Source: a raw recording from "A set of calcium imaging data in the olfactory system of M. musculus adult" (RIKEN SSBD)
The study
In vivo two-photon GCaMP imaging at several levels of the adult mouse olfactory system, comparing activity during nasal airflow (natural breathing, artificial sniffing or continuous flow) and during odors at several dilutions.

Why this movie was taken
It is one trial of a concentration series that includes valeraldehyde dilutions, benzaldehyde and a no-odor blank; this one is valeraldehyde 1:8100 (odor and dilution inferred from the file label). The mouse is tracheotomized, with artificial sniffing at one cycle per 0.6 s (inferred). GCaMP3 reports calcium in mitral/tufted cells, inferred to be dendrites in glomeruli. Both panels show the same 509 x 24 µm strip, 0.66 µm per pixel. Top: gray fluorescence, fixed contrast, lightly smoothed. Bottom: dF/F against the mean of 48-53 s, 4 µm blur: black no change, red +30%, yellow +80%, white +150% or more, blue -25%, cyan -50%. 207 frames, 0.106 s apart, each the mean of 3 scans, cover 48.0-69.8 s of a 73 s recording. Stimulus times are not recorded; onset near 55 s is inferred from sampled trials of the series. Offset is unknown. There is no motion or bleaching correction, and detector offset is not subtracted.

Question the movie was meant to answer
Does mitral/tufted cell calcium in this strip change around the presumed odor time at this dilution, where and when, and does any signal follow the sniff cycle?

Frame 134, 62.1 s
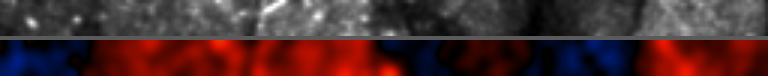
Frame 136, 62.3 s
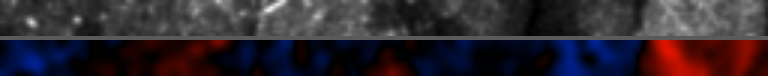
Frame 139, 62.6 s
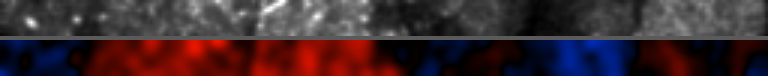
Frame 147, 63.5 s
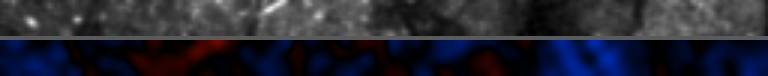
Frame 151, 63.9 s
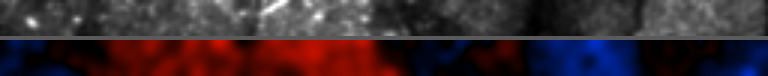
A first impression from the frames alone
After odor, the strongest responder loses its airflow rhythm as well as its baseline calcium, and the rhythm returns first. Frames and notes: from 62.1 to about 66.0 s this glomerulus sits about 10% low with almost no sniff pulse, while the centre pulses at full strength. Pulses reappear from 66.2 s, still on a lowered baseline. The notes report the same loss at 1:2700 and not in the no-odor trial. Inference: mitral/tufted cells here are briefly decoupled from the sniff. Adapted or presynaptically inhibited sensory terminals could cause both losses, because odor and airflow use the same axons. A purely postsynaptic hyperpolarisation would have to remove a small rhythm almost completely. The result would be a glomerulus-specific refractory period for mechanosensory input, left behind by odor.

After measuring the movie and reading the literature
After odor, a glomerulus briefly loses its sniff rhythm
In two of two weak-odor trials in one mouse, the glomerulus most excited by the odor stayed below its normal calcium level afterwards and almost stopped following the airflow rhythm for about three seconds, and the rhythm then recovered before the resting level; the cause was not tested.

Cause first: it is untested. The reading of the first reader needs sensory-axon or glutamate imaging, and the dataset movies available show only output-cell calcium, from one strip of one mouse.

What is seen is firm within that limit. With each artificial sniff, glomeruli brighten and dim. After valeraldehyde 1:8100 the strongest responder keeps 0.07 of its rhythm at 62.4-65 s; after 1:2700 it keeps 0.11; in the blank it has 1.26. All 14 tiles of the glomerulus fall below their lowest pre-odor cycle in both odor trials, none in the blank. Its central neighbors keep 1.1-1.2 of theirs. So the count is 2 of 2 weak-odor trials. It does not extend to recruited glomeruli in general: the second one keeps 0.74 and 0.84.

Frame averaging and display cannot do this to one glomerulus, and sideways motion there is negligible. Fine structure matches less well just after odor (0.89 and 0.92) and returns to 0.99, so a small focus contribution remains possible. The stated 10% drop is right for the dF/F panel; the gray panel gives about twice that.

The rhythm does return first, by 1.3-2.1 s in both trials with equal smoothing. Yet this needs no separate mechanism. Troughs stay low while peaks return, and a threshold model with matched pulses gives leads of 1.0-2.2 s for short calcium decay, 0.7-1.1 s for a slower one; a gain loss gives at most 0.4 s.

Several results count against a refractory airflow input produced by prior excitation. L was excited and kept its rhythm. C was not excited, yet lost 58-71% of its rhythm during weak odor with an 8% lower mean. Suppression and rhythm loss usually go together after odor, 7 of 9 cases by phase-free amplitude, but benzaldehyde E and 1:100 B are exceptions, and part of C's loss is a phase change. The blank also shows stimulus-time responses, so residual odor may feed the basal rhythm.

Published dual imaging (PMC8059884) links suppressed output calcium to reduced glutamate, which makes reduced input plausible. What remains new, against the passages read, is the seconds-long, single-glomerulus loss of airflow rhythm after odor and its order of return. The likely source paper could not be opened. I keep the observation, hold the threshold account at 0.6 and the refractory mechanosensory account at 0.2.

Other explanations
1. Loss of airflow input in adapted or presynaptically inhibited sensory axons, specific to this glomerulus (first reader). For: confined to R at low dose, prompt, while neighbors pulse. Against: L, also strongly excited, keeps its rhythm in 2 of 2 trials; and glomerulus C, not excited, loses 58% and 71% of its rhythm during low-dose odor with mean only 8% down, so prior excitation is neither enough nor needed for rhythm loss. Required test, axon imaging, cannot be run. About 0.2.
2. Local GABA inhibition or after-hyperpolarization of output cells. For: C. The objection that it must remove a small rhythm completely fails if calcium needs spikes. Not separable from the preferred account; about 0.3 as source of low drive.
3. Basal rhythm of this valeraldehyde-sensitive glomerulus is partly residual odor in the air. For: in the blank L, A and R rise 30%, 19% and 10% near stimulus time. Against: R's rhythm is largest in the blank, trial number 1, though trial order is inferred from file numbers. About 0.15.
4. Focus or motion: lower fine-structure correlation speaks for it, preserved neighbors, unchanged position and the repeat against. About 0.05.
5. Indicator nonlinearity at low calcium: may exaggerate the loss; untested.
6. Loss of airflow: excluded, A and B keep pulsing.
Rivals 1-3 concern the source of low drive and overlap with the preferred account.

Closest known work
Nearest opened: PMC8059884 (passages only). Same: mitral/tufted calcium falling below ongoing level, nearly always with reduced glutamate, discussed as OSN adaptation, receptor inhibition or reduced external tufted drive. Differs: its suppression window ends 500 ms after odor offset. Left as new, as far as the passages read show: seconds-long loss of the airflow rhythm after odor in one glomerulus, and rhythm returning before baseline.
PMC4585128 (opened): odor responses reduced for minutes after 30 s odor, attributed to periphery; not airflow rhythm. PMC7378796 (opened): sniff-locking without odor; no post-odor loss in passages read. PMC13116878 (opened): basal and airflow activity differ by glomerulus. PMC6397952 (opened): cells signalling concentration decrements. PMC8474650 (opened): mitral/tufted adaptation beyond receptor neurons. PMC6597857 (opened): detection of suppression depends on baseline activity. PMC3610170 and PMC4672005 (opened): nothing matching in passages read. Not openable: PMC3761593 (odor afterimage), PMC4299258 (mechanosensitivity), PMC6666444 (peripheral adaptation), PMC3690468.

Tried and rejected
Lateral motion, duplicate frames and black clipping, general loss of airflow (A and B intact), conversion to double frequency, a few pixels driving the result (14 of 14 tiles), unequal smoothing causing the lead (three matched windows). Rejected: that all recruited glomeruli lose the rhythm (L does not), that all suppressed glomeruli do (E and B exceptions), and that rhythm-first recovery needs two mechanisms. My first toy model was replaced because its pulses were too small. E's low-dose traces were not used: its pre-odor rhythm is irregular.

